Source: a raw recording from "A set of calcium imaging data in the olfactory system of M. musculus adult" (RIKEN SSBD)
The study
In vivo two-photon GCaMP imaging of sensory neurons, their axon terminals in glomeruli, and mitral/tufted cells, comparing activity during nasal airflow and during odors at several dilutions.

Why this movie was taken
It is one of many trials, in a series pairing guaiacol or acetophenone with periodic or continuous airflow. By its labels, this trial is acetophenone 1:100 with periodic airflow, one artificial sniff per 0.6 s. The tissue is olfactory bulb mitral/tufted cells, inferred to be dendrites in glomeruli; the GCaMP variant is not recorded. Both panels show the same 509 x 24 µm strip, 0.66 µm per displayed pixel. Top: fluorescence (gray, fixed contrast, lightly smoothed). Bottom: dF/F against the mean of 47-52 s, blurred by 4 µm: black no change, red +30%, yellow +80%, white +150% or more, blue -25%, cyan -50%. There are 207 frames, 0.106 s apart, each the mean of 3 scans, covering 47.0-68.8 s of a 76 s recording. Stimulus times are not recorded; odor onset near 54 s is inferred from other trials. Motion and bleaching are uncorrected, detector offset is not subtracted, and no breathing trace exists.

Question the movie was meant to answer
Does fluorescence in this strip change around the inferred odor time or with the sniff cycle, and if so where, in which direction and for how long?

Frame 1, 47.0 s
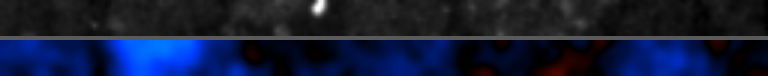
The strip probably crosses several glomeruli of the olfactory bulb, where sensory axons carrying the same odorant receptor release glutamate onto the apical dendritic tufts of mitral and tufted cells. GCaMP in these tufts reports calcium entering through voltage-gated channels and NMDA receptors, so it follows excitation with a lag. In other work, airflow alone can drive some glomeruli, at least partly because sensory neurons respond to mechanical force as well as to odorants [PMC7378796], while periglomerular and other interneurons inhibit the tufts. This trial asks how acetophenone changes activity already paced by an artificial sniff every 0.6 s.

Odor is not expected until about 54 s, so this is the airflow-only state. The tufts are mostly dim, with one compact, intensely fluorescent body about 10 µm long, cut by the edge of the strip, perhaps a small soma or a thick dendrite in cross-section. One domain about 65 µm wide, a plausible glomerulus, sits roughly 25-30% below its own 47-52 s mean, and a second, farther along the strip, is about 13% below. Their calcium must therefore be higher at other moments before odor, which would fit sniff-locked cycling caught in a trough, but a slow drift or tissue motion could do the same; one frame cannot separate them.

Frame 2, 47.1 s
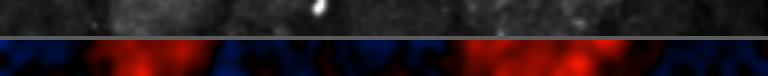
Two groups of tufts are excited together within about 0.1 s, several seconds before odor is expected. The first glomerulus-like domain swings from about 25-30% below its mean to roughly 15-20% above it, and its raw fluorescence visibly rises. A second domain, about 95-110 µm wide and perhaps more than one glomerulus, goes from near baseline to a similar level, while the tissue between stays near or slightly below its mean.

Each domain brightens across its width within one frame, as expected if a shared volley of glutamate from sensory axons depolarizes many tufts and opens their calcium channels. Airflow probably drives it, through mechanical force or background odor, but one rise cannot establish sniff-locking. The jump is too fast for slow drift, and the intensely fluorescent body stays put, arguing against sideways motion, though not a small focus shift. The weaker trough noted earlier lies mostly beyond this second domain and only returns to near baseline.

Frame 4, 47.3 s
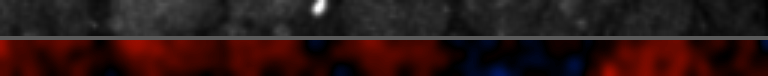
The domains are now passing through excitation at different times rather than together. The first glomerulus-like domain peaks about 0.1 s after the previous frame, at roughly 30% above its mean, then falls to about 10%. The second domain is already declining by then and ends near or slightly below its mean. The tissue just beyond it, where I noted a weak trough, rises about 15-20% and is still about 13% up, so it is probably a separate glomerulus, active later than the second domain. The tissue between the first and second domains also rises weakly, by less than 10%.

In other work, glomeruli and their mitral and tufted cells differ in the sniff phase they prefer and in how long they respond, with diversity beyond that of the sensory input [PMC6597857], so receptor timing and local inhibition could both contribute. Such lags could explain the sequence, and clearance of calcium between volleys the second domain's drop. The weak, widespread rise could be out-of-focus neuropil or a small focus shift. Whether the order repeats every 0.6 s remains to be seen.

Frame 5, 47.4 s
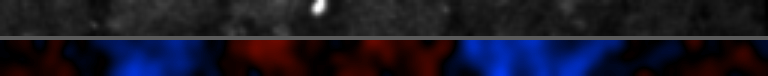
The first and second glomerulus-like domains have both swung into a low-calcium phase. The first goes from about 10% above its mean to 10-15% below within 0.1 s, one step of a fall that began at its peak about 0.2 s earlier. The second, already declining, sinks to a similar level, keeping its lead. The late-active tissue beyond it returns to its mean, so it did not stay up for long, while the tissue between the two main domains remains weakly above its mean.

Glutamate drive to these tufts has probably lapsed between airflow pulses, with calcium extruded and perhaps periglomerular inhibition speeding the fall. Being below the mean does not itself show inhibition, because that mean includes the peaks. The first domain was about 25-30% low at 47.0 s and is falling again, so rise and fall take roughly 0.4-0.5 s, compatible with a 0.6 s sniff but not yet a repeat. Uniform dimming is unlikely given the steady tissue between. A staged fall like this is plausible for a fast GCaMP, though the variant is not recorded and local focus shifts are not excluded.

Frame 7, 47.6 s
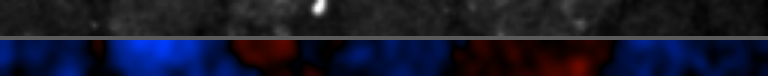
The tufts of the second glomerulus-like domain are being excited again, while the first domain is only leaving its trough. At 47.5 s the first domain sinks to about 27% below its mean and the second stays about 16% below. By 47.6 s the second has risen to roughly 5% above, with raw fluorescence rising and small points brightening within it, perhaps dendritic branches filling with calcium. The first has recovered only to about 15% below, and the late-active tissue is about 8% low.

This arrangement resembles 47.0 s, so the pattern has returned after about 0.6 s: the first evidence for sniff-locking, probably from a new airflow-driven glutamate volley. The second domain leads both rise and fall, so the joint rise at 47.1 s probably hid a short lag. The tissue between also divides, staying slightly raised beside the first domain but dipping nearer the second. Opposite phases argue against uniform brightness changes, but focus shifts locked to airflow or breathing remain possible.

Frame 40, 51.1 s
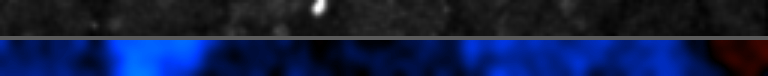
The tufts keep the same airflow-paced rhythm about six sniffs later, with no clear change in strength before the expected odor. In the cycle ending here, the second domain climbs first, from about 18% below its mean at 50.5 s to about 15% above at 50.7 s. The first domain jumps from about 26% below to 18% above between 50.6 and 50.7 s, peaks near 25% at 50.8 s, and is back at about 28% below by 51.1 s. The late-active tissue peaks at 50.8 s, and the tissue between the domains rises weakly around 50.9-51.0 s.

The order I questioned at 47.3 s therefore recurs, with similar peaks and troughs: the second domain leads the first by about 0.06 s, and the tissue between the domains comes last, roughly 0.17 s behind the second. Each glomerulus seems to have its own sniff phase, probably set by receptor input and local inhibition. The steady amplitude gives no sign of strong adaptation or bleaching. Fixed domain borders, staggered timing and the steady compact body favor neural activity; sideways motion locked to the rhythm is not seen, though focus shifts are not excluded.

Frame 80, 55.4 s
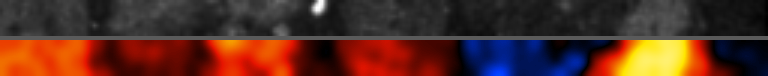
Acetophenone has probably reached the epithelium and added strong glutamate drive to several glomeruli. The late-active tissue beyond the second domain, near the strip's far end, responds first: it is already about 110% above its mean at 54.7 s, when the near-end tufts have reached only about 20%. It passes 150% in places by 54.8 s and then declines steadily to about 95% without a new sniff peak. The near-end tufts reach about 150%, the display limit, by 54.9 s and fall to about 45% by 55.4 s, so their calcium does not clear fully between sniffs. Summed GCaMP decay, lingering odor or prolonged dendritic depolarization could sustain both.

Recruitment is staggered. The domain just beyond the compact body peaks near 95% at 54.8 s, the second domain near 50% at 54.9 s, and the tissue before the body near 90% at 55.0-55.1 s. What I called tissue between the main domains therefore holds at least two glomerulus-like units.

The first domain changes differently: its peak barely grows, to about 33%, but it skips its usual trough of nearly 30% below and stays slightly above its mean, so its swing shrinks. The second still dips about 10% below. Such glomerulus-specific changes, with the body fixed and tissue at the far edge near baseline, argue against motion.

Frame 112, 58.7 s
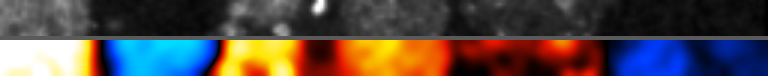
The odor response has split into persistently excited glomeruli and others held below their means, while airflow or odor pulses still pace the excited ones. The first domain dropped below its mean at about 55.5 s and has sunk to about 42% below all cycle, lower than its pre-odor troughs, with its rhythm lost. The far-end domain crossed its mean at about 56.3 s and is now about 20% below, nearly unmodulated, so its excitation was a single transient lasting about 1.5 s.

The near-end tufts cycle between roughly 60% and over 150%. The units flanking the compact body reach about 90-105%, the one beyond it almost clearing its calcium between pulses. The second domain still rises 35-40% and dips below its mean, so airflow has not stopped. Weakened receptor input, through receptor-neuron adaptation or presynaptic inhibition, or lateral inhibition through periglomerular and short-axon cells could silence the other two. In other work, mitral/tufted suppression was nearly always matched by less glutamate input, with little evidence for lateral inhibition [PMC8059884]; neither is imaged here. Sharp borders between oppositely changing neighbors argue against motion.

A round profile about 10 µm wide before the compact body holds near 95% while the surrounding neuropil falls to about 15%; it is perhaps a juxtaglomerular soma, clearing calcium more slowly than thin dendrites.

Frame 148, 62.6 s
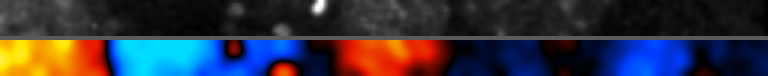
The strong odor drive has ended abruptly, and airflow pacing has returned with a new timing. After a last full pulse at 60.4-60.5 s the near-end tufts fall from about 150% to 14% by 61.0 s and just below their mean by 61.6 s. The unit beyond the compact body falls from nearly 100% to about 20% below within 0.8 s. The unit before the body falls too and stays down, its neuropil 20-25% low. So sudden a loss across three units probably marks odor offset rather than gradual adaptation. The near-end tufts and the unit beyond the body skip the next pulse, while the second domain still rises weakly, peaking at 61.4 s; airflow therefore probably did not stop.

At 61.9 s the skipped units resume together, the near-end tufts cycling between about 5% and 55-65%, the unit beyond the body between about 10-20% below and 30-60% above. The second domain now follows them by 0.1-0.2 s, although it led them before odor. Their drive has therefore shifted within the sniff cycle, perhaps through residual odor or altered inhibition.

The first domain remains about 46% below its mean and the far-end domain about 25%, hardly lower than before, with almost no rhythm. Within the silent unit, the round profile fades to about 45% and a smaller neighbor to about 10-15%, with little rhythm, supporting separate juxtaglomerular somata that clear calcium slowly or are still active.

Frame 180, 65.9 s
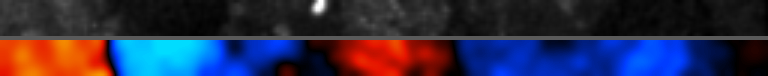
The bulb has settled into a split state: some tufts still follow each sniff while others stay silent. The near-end tufts cycle between about 5-10% and 75-85%, having grown from about 65% at 62.6 s to 86% at 63.1 s before easing to about 74%. The unit just beyond the compact body swings from about 5-15% below its mean to about 50-55% above, without weakening. Both still lead the second domain by 0.1-0.2 s, and its peaks are small, near 5-15%.

The first domain remains about 46% below its mean, the far-end domain about 25% below, and the neuropil of the unit before the body about 15-25% below, with almost no rhythm. Reduced receptor input or sustained inhibition probably holds them down while airflow continues. Residual odor released with each air pulse could explain the strong pacing of the others; their shifted sniff phase argues against simple amplification of the earlier airflow response.

The juxtaglomerular profiles do change: the larger falls from about 45% to 5%, the smaller from 10-15% to about 10% below its mean. Loss over seconds is slow even for GCaMP, suggesting slow somatic calcium clearance or gradually waning firing.

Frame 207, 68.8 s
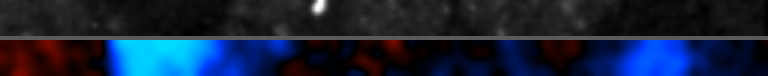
The bulb ends the clip still split, with some glomeruli paced by airflow and others silent. The tufts just beyond the compact body climb from near their mean to about 55-60% above by 68.5 s, then clear their calcium by 68.8 s. The near-end tufts rise slightly ahead but peak near 45%, down from about 75% at 66.0 s, so their drive is waning while their neighbor's is not. The second domain is 15-20% low while these units peak, then rises to about 10% at 68.6-68.7 s, still following them, the reverse of its lead before odor.

The first domain stays about 43% down and the far-end domain about 25%, with almost no rhythm and no real recovery some 14 s after the inferred onset. General bleaching or lost airflow would not spare the paced neighbors, so reduced receptor input or local inhibition remains likelier. Because detector offset is included, the true calcium-signal loss may be larger. The neuropil of the unit before the body is now only about 10-15% low, and its larger juxtaglomerular profile sits at its baseline, so that slow decay has largely ended.

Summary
Mitral/tufted dendrites in this strip, probably spanning several glomeruli, follow receptor-neuron glutamate release, shaped by local inhibition; GCaMP reports the resulting calcium. From 47 s, airflow alone paced most units every 0.6 s. The first domain swung between about 28% below and 27% above its mean, the second domain leading it by about 0.06 s and the near-end tufts by 0.12 s. From 54.7 s, probably when acetophenone arrived, the far-end domain rose first, then the near-end tufts and the units around the compact body, within about 0.2 s. The first domain fell below its mean at 55.5 s and the far-end domain at 56.3 s; both then stayed down without a clear rhythm.

The excited units held a pulsing response for about 6 s, then collapsed together at 60.5-61.0 s, probably at odor offset. The near-end tufts and the unit beyond the body resumed cycling at 61.9 s, now leading the second domain by almost 0.2 s. The split state persisted to 68.8 s, with near-end peaks declining from about 85% to 45%.

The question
Fluorescence clearly changes with the sniff cycle and around the inferred odor time, although stimulus and breathing times are missing. Before odor, the rhythm has a 0.6 s period with fixed lags between domains; in a trial of the same series with continuous airflow it is absent, so airflow pacing is well supported. After onset, the near-end tufts rise to 150% or more for about 6 s and keep a smaller paced response to the end. The far-end domain is excited for about 1.5 s, then stays 20-25% below. The first domain stays 42-47% below from 58.7 to 68.8 s, with almost no recovery. Sharp borders, opposite signs and a fixed body argue against motion. A repeat acetophenone trial shows the same pattern, and guaiacol excites the far end but not the near end, so acetophenone is the likely cause of the near-end response.

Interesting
Suppression outlasts excitation. The first domain is still about 43% down some 8 s after the collapse. The duration is fairly certain, the cause is not. After guaiacol, the far-end domain also drops about 20% although the near-end tufts were never excited, so inhibition from those tufts is not required for such a drop. Peripheral adaptation has been shown after prolonged odor [PMC4585128], and mitral/tufted suppression usually follows lost glutamate input [PMC8059884]. Imaging axon terminals alongside dendrites, with GABA receptors blocked, would separate these.

Near-end tufts and the unit beyond the body follow sniffs far more strongly after the collapse than before odor, near-end peaks of 45-85% against swings of about 8% either way. They also switch from trailing the second domain to leading it. The repeat trial shows both changes; continuous airflow abolishes the cycling, and guaiacol does not produce them. Residual acetophenone carried by each air pulse is likeliest, and simple gain in the old airflow response less likely because the phase moved. A photoionization detector and clean-air washout would test it.

The near-end tufts and the unit beyond the body skip a sniff around 61.0-61.7 s, in the repeat trial too, while the second domain still rises weakly. A complete airflow gap is therefore unlikely; brief post-odor inhibition or falling odor concentration could explain it. Recorded nasal pressure and blank-odor switching would decide.

